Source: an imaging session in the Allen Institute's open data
# Cells in mouse visual cortex that wait for a patch to move against the flow

In one small column of a mouse's primary visual cortex, 180 neurons responded strongly when a patch of dots drifted forward, toward the nose, while the dots around it streamed backward. They barely noticed the patch alone, and they ignored the backward stream. The mirror image, a backward patch in a forward stream, contains just as much disagreement between patch and background. Only one cell out of 2,892 preferred it to its parts.

These neurons, called counter-motion cells here, behaved as a group. They shared nearly the same tuning, and were already active together on a blank screen before the session's first dots appeared. The measurements come from one session in one mouse, with no record of its running or eye movements available. The lopsidedness is beyond doubt in this piece of cortex, but its cause and its generality are open.

## The circuit and what it was shown

Primary visual cortex holds a map of the visual field. Each neuron is driven from a small region, its receptive field, and is influenced by a much larger surround. Input from the thalamus arrives most densely in layer 4 and passes up to layers 2 and 3. Layer 1, at the surface, contains sparse inhibitory neurons among axons from distant areas. Comparing centre with surround could help this circuit separate a moving object from the image motion caused by the animal's own movement.

The mouse was a male of about six and a half months, with a fast calcium indicator in the cell bodies of both excitatory and inhibitory neurons. A two-photon microscope followed eight planes, each 400 µm wide, from 56 to 346 µm deep, 9.5 times a second. That reaches from layer 1 to about the top of layer 4. Responses are given in noise units, multiples of each cell's own frame-to-frame measurement noise.

The mouse watched passively. It saw small gratings that mapped receptive fields, then large drifting gratings, then two minutes each of grey and black screen. After that came 51 minutes of dots moving at a single speed, one second at a time, in 92 conditions repeated 22 times each. Dots filled a fixed central patch roughly 25° across, or the whole screen, or patch and background with different directions in each. All, 60% or none of the dots moved coherently. A quarter of the cells had a mappable receptive field. These centred 11° above the middle of the screen, probably near the patch's upper edge.

"Backward" here means from nose toward tail, the way scenery slides past a walking mouse. That naming assumes the convention of earlier Allen Institute work (Millman and colleagues, 2020). The asymmetry itself does not depend on the names.

## One pairing of motions recruits its own population

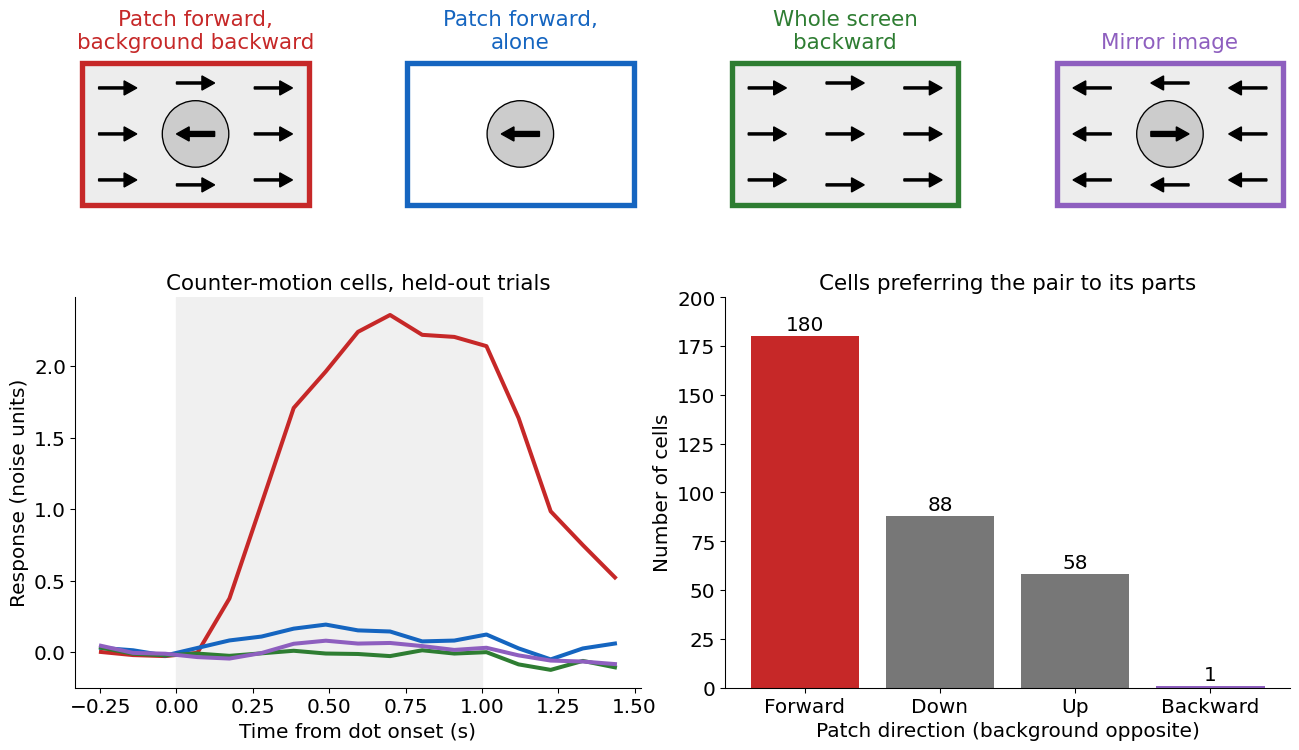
A counter-motion cell is one that responded more to the forward patch on a backward background than to each of three simpler stimuli: the patch alone, whole-screen backward motion and whole-screen forward motion. The 180 such cells made up 6.2% of the population. Mismatching trials and stimuli never produced more than two.

The parts of the stimulus did very little. In the clearest cells, chosen on half the trials and measured on the other half, the pairing evoked 2.0 noise units (all 180 averaged about 1.5). The patch alone evoked 0.13, whole-screen backward motion nothing, whole-screen forward motion 0.14 and the mirror image 0.05. The whole was thus about fifteen times the sum of its parts. With only 60% of the dots moving coherently, the response fell to 45% of its full size.

The preference was large enough to tilt the whole column. Of all 92 conditions, this pairing produced the greatest average response, 2.4 times that of the median condition. It was also dependable. The group responded on 65 of the 66 trials in which the patch moved forward, or within 45° of forward, against the backward stream. The one failure was the session's very first dot trial. The response did not grow with repetition: the first exact pairing already evoked a larger than average response, and the later repeats were about a quarter weaker than the earlier ones.

The behaviour suggests a threshold that is crossed only when two signals coincide. Cells excited by opposing centre and surround motion are known in the mouse superior colliculus, a midbrain visual centre, where an opposite surround boosts the response to the centre (Barchini and colleagues, 2018). The cortical cells here differ in one respect, since neither patch nor background alone gave them much response to boost.

## Their preferred direction moves with the background

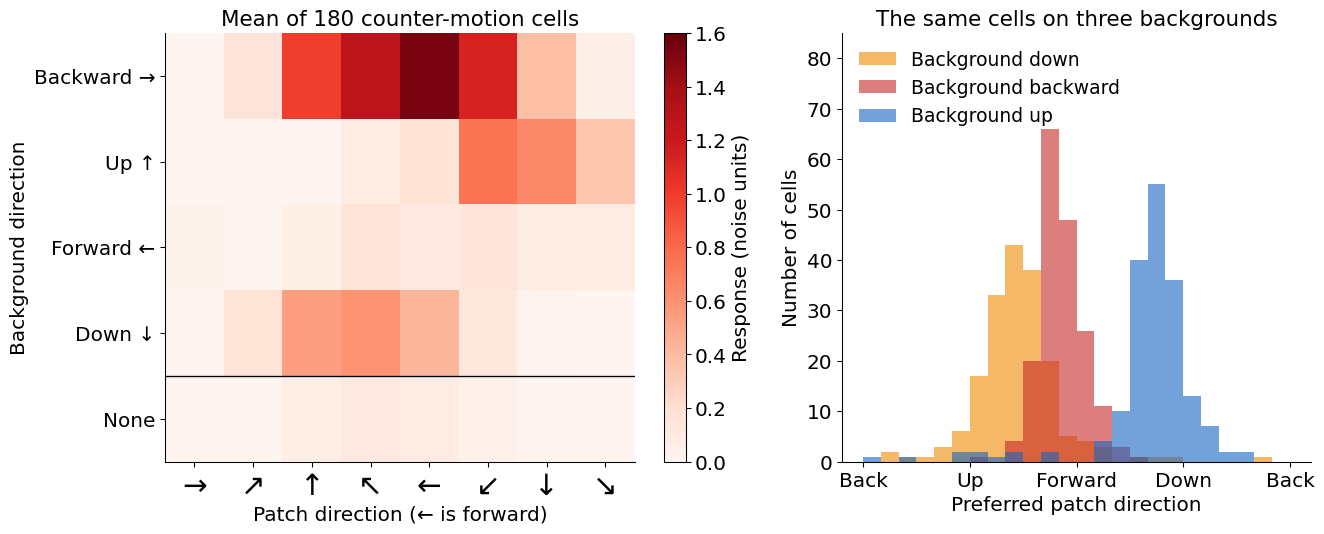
Counter-motion cells had no fixed favourite direction for the patch. Take 90° as up, 180° as forward and 270° as down. On a backward background the group preferred 166°. When the background moved down, the preference swung up to 130°. When the background moved up, it swung down to 249°. That is a shift of about 120° in the same neurons, and 88% of them shifted the same way. On a forward background, no patch direction drew more than about a tenth of their best response.

Vertical opposition therefore worked too, at a little under half strength, and it largely drew on the same cells. A downward patch on an upward background recruited 88 cells, and the reverse recruited 58. About two thirds of each set were counter-motion cells. The column did not appear to hold a separate team for each direction of disagreement.

The members were much alike, even across pairings that played no part in defining them. The group's average pattern of responses accounted for about four fifths of the repeatable variation in a typical member.

One simple rule captures most of this: subtract the background's velocity from the patch's, and respond more the larger the difference is and the closer it points to forward. It predicted about 90% of the variation in the group's mean response across pairings, on held-out trials. The angle between the two motions alone predicted 32%. The rule is not unique, however. A preference for backward backgrounds, scaled by how much the patch disagrees, predicted 87%, and a thresholded sum of separate patch and background signals predicted 78%.

Nor is the rule exact. An upward patch on a backward background has the same velocity difference as a forward patch on a downward one, yet it drew twice the response, 0.9 noise units against 0.4. Pure subtraction also fails to explain why a forward patch on an empty screen did so little. The cells seem to need a visible background to compare against.

## The signal builds slowly and is spread across the visual map

Cells that answered the lone patch reached half their response about 70 ms after the dots appeared. Counter-motion cells stayed flat for the first 100 ms, began to rise at around 150 ms and reached half height at 280 ms. The delay was the same in shallow and deep members. They then stayed active until the dots vanished.

Most of that lag came with the stimulus, because the whole column was slow when dots filled the screen. Shown the same pairing, other cells took 180 to 220 ms to reach half height, including those that answered the lone patch so quickly. Counter-motion cells trailed them by only 60 to 90 ms, and lacked the small early response that the others gave.

Small gratings revealed a receptive field in only 15% of counter-motion cells, against 36% of other cells matched for depth and signal quality. Those few fields lay mostly out in the background, typically 25° from the patch's centre against 18° for other cells, so the patch need not be these cells' "centre". Large gratings, with few repeats, excited about 1% of members, but also under 5% of all cells. A survey using gratings alone would have classed most members as unresponsive.

They were spread across the whole imaged area. From one third of it to the opposite third, the column's receptive fields shifted by 22°, from one side of the patch to the other. Yet counter-motion cells made up 6 to 7% of the neurons in every third, and they ignored the mirror image in each. This argues against a purely local cue, such as dots colliding at one edge of the patch, because the mirror image puts the same collision at the other edge. Sensitivity to shear along the patch's upper edge is harder to exclude.

The shared tuning and the weak, displaced receptive fields suggest a signal that has been pooled over a wide area. It could be computed elsewhere and delivered by feedback from higher visual areas, or by the colliculus through the thalamus. It could also build up through local excitation. Both ideas are guesses, and the modest extra delay fits either.

## The group is active together before any dots appear

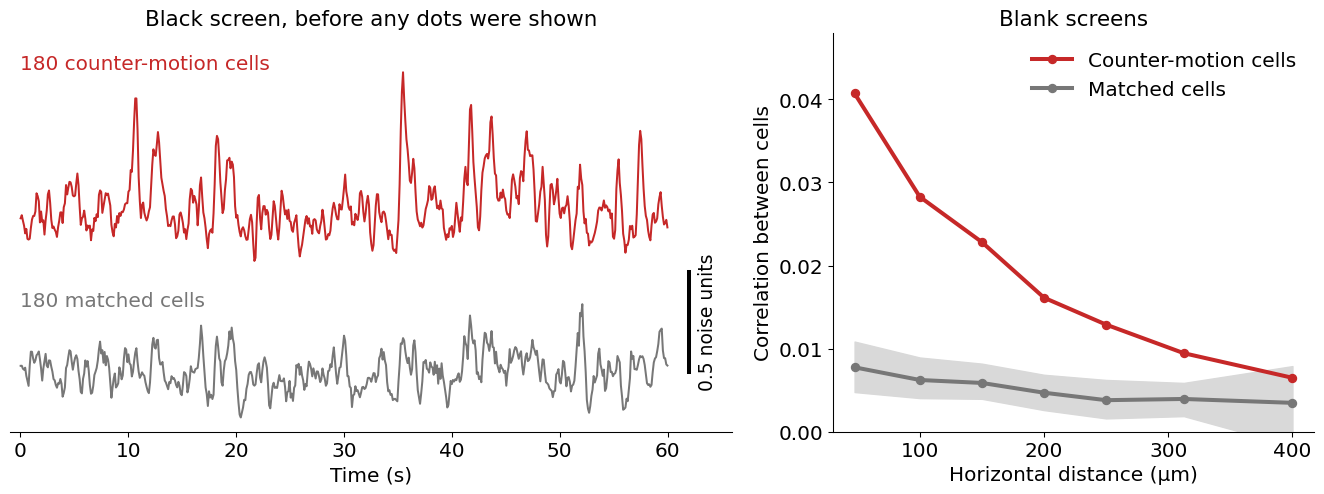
During the four minutes of grey and black screen, counter-motion cells produced brief joint bursts, shown here in a minute chosen to display them. The largest reached about half the height of a typical response to their favourite stimulus. The mean correlation between two members was 0.021, against 0.005 for matched cells. Such values are small partly because single-cell signals are noisy. Equally large groups chosen for sharing an ordinary direction preference reached only 0.007 to 0.012.

The bond was equally present on grey and on black, and it held between cells in different planes (0.020). Part of it came from members following the whole population closely, since other cells that did so reached about half their correlation. The rest was their own: removing the fluctuation common to the population left 0.012 between members and nothing between matched cells. The session's dot trials cannot have created it, because they came later, though the mouse may have seen such dots on earlier days.

Distance mattered a good deal. Members within 75 µm of each other horizontally correlated at 0.041, and those more than 250 µm apart at 0.010. Members were also mildly clustered, with 25% more close neighbours in other planes than matched cells had. So the group does not always switch on as a whole. At rest it appears to be active in local pieces, which the right stimulus recruits all at once.

Anatomy from another mouse shows that neurons with similar responses connect preferentially, within and across layers and through feedback pathways (Ding and colleagues, 2025). Such wiring would explain both the shared tuning and the shared bursts. A common input with a coarse spatial map would do so equally well.

## The rest of the column sorts dots by extent, position and depth

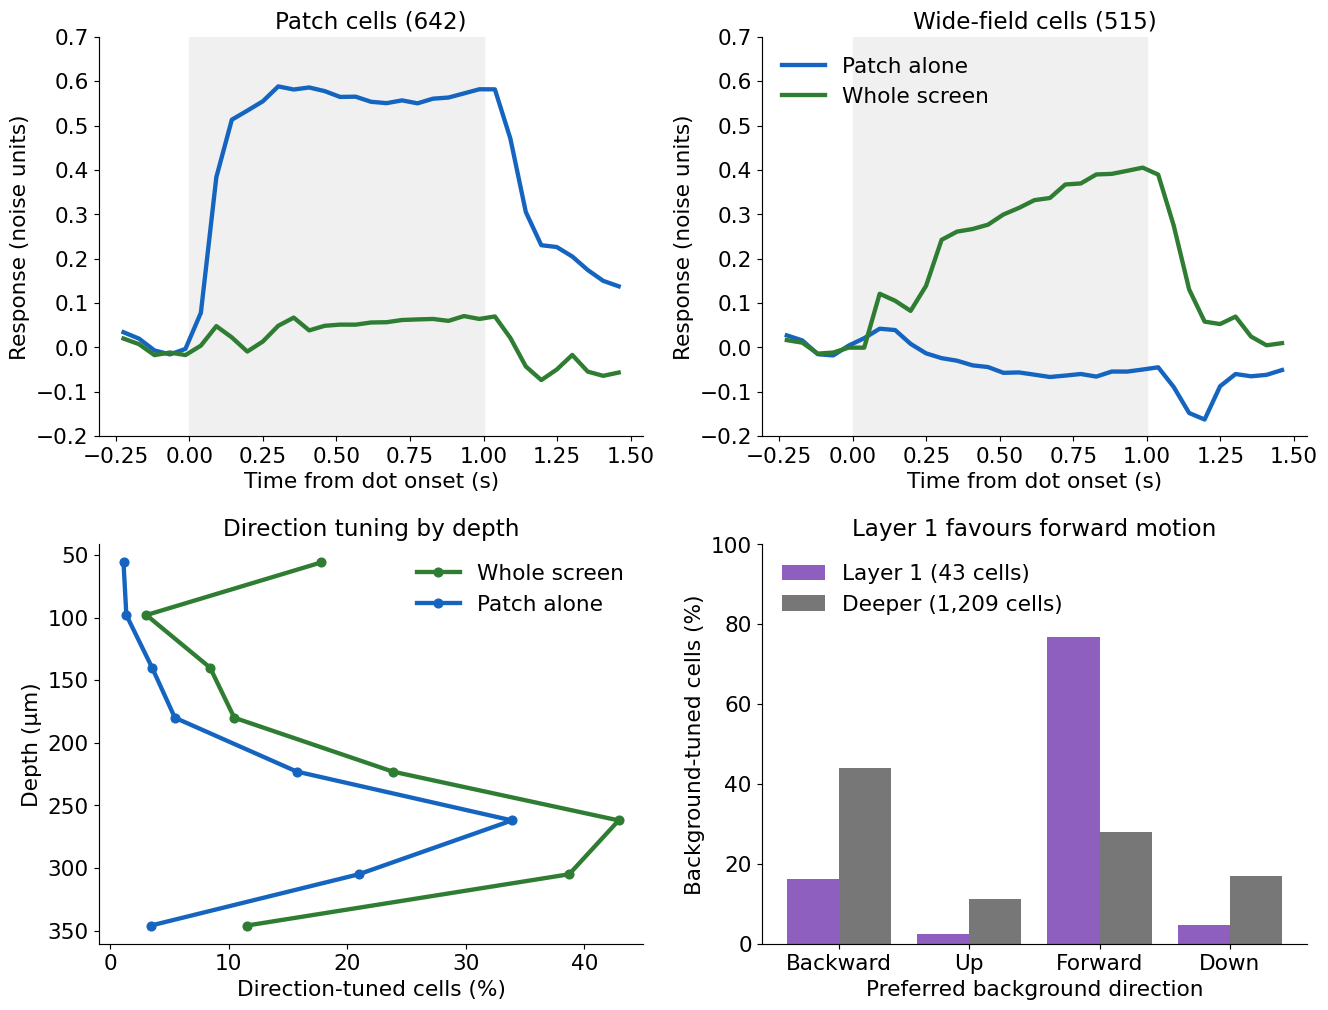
Far more cells cared about how much of the screen was filled. Patch cells, 22% of the population, responded more to the lone patch than to the whole screen. Filling the screen with dots removed about 90% of their response on held-out trials, or about 80% without correction for fluorescence from surrounding tissue. The suppression was there from the start, with no sizeable initial burst. As a group these cells were nearly indifferent to coherent motion. Randomly moving dots drove them at least as well as coherent ones, and suppressed them nearly as well. Even an opposing background left them at only a fifth of their lone-patch response.

Another 18%, called wide-field cells here, preferred the full screen. They gave a small early response, dipped at about 200 ms, reached half height at 270 ms and kept climbing for the rest of the second. Of these, 43% were tuned to the direction of whole-screen motion.

Position explains part of this split. Among cells with receptive fields centred inside the patch, 60% were patch cells and 12% wide-field cells. Beyond 20° from the patch's centre, the shares were 21% and 27%. Many wide-field cells may therefore prefer the full screen simply because the patch misses their receptive field.

Surround suppression in mouse cortex is known to be partly inherited from retina and thalamus and partly supplied by local inhibitory neurons. Both can act within a single imaging frame, so either could produce the prompt suppression here. Filling a dark screen with dots also makes it brighter, so extent and brightness cannot be separated.

Ordinary direction tuning depended steeply on depth. Between 98 and 180 µm, only 4% of cells distinguished the directions of the lone patch. Between 262 and 305 µm, 27% did. For whole-screen motion the figures were 8% and 41%. Stronger signals do not explain the gap: among cells with similarly strong patch responses, 19% of shallow and 55% of deep cells were tuned. Tuning fell again at 346 µm, where the image was poor. Direction selectivity for gratings is also known to grow with depth (O'Herron and colleagues, 2020), and closeness to direction-selective thalamic input is one plausible reason.

The shallow cells still carried direction collectively. Together they identified which of eight ways the whole screen moved on 64% of held-out trials, against 92% for the deep cells and 12.5% by chance.

Counter-motion cells did not follow the depth gradient. They made up 8% of the shallow cells, 3% at 262 µm and 8% again at 305 µm. In upper layer 2/3 they were thus about as common as cells tuned to the direction of whole-screen motion.

## Layer 1 prefers the opposite background

The 90 cells at 56 µm lay in or at the edge of layer 1, so most were probably inhibitory. Only one distinguished the directions of the lone patch, but 43 distinguished the directions of the background. Of those, 33, or 77%, preferred forward motion, compared with 28% of background-tuned cells deeper down. The layer's mean response to a forward background was two to three times that to the next best, and what the patch did made little difference.

Forward is exactly the background on which counter-motion cells stayed quiet, so it is tempting to think that layer 1 vetoes them. The trial-by-trial evidence leaves this open. With forward backgrounds, the two groups rose and fell together (correlation about 0.5), but only because both followed the rest of the column. With that common fluctuation removed, the correlation was near zero. Layer 1 cells closely followed the column's slow swings in activity, and forward backgrounds nudged that slow activity upward for a few seconds. Their preference may therefore reflect long-range visual input, the mouse's reaction to that motion, or both.

## What could mislead, and what the cells might be for

A fifth of all cells showed no detectable response to anything. They made up 36% of the dimmest quarter of cells and only 7% of the brightest, so much of this silence is probably a limit of the measurement. The counter-motion cells add a second caution, since a cell that ignores every simple stimulus may be waiting for a combination.

The counter-motion response is unlikely to be an optical artefact. It was about ten times larger in the cell bodies than in the tissue around them. The asymmetry remained without correction for that tissue, at 229 cells against none. The pairing and its mirror image should be equally bright, the focal planes drifted by no more than 1.5 µm, and suspected duplicate cells were counted once.

Arousal could be judged only from the column's own slow activity. By that measure, the pairing and its mirror image left the cortex about equally roused. The group also responded about as strongly in the calmest third of trials as in the most active third, at 1.3 and 1.2 noise units. Eye movements remain untested. A backward background alone did nothing, so simple tracking of the background is not enough. But the eyes could follow forward and backward backgrounds unequally, or move specifically in response to the pairing.

Why this pairing? One guess comes from geometry. When an animal walks straight ahead, every stationary thing beside it slides backward, near things faster than far ones. A patch that moves backward relative to its background might be only a nearby stone. A patch that moves forward against the backward flow must be moving by itself. Cells that favour that case would flag another creature with few false alarms. If so, the same bias should appear in other mice, and it should stay tied to the nose-to-tail axis in the other hemisphere. If it varies from column to column, this recording has instead caught one piece of a larger map of relative motion.

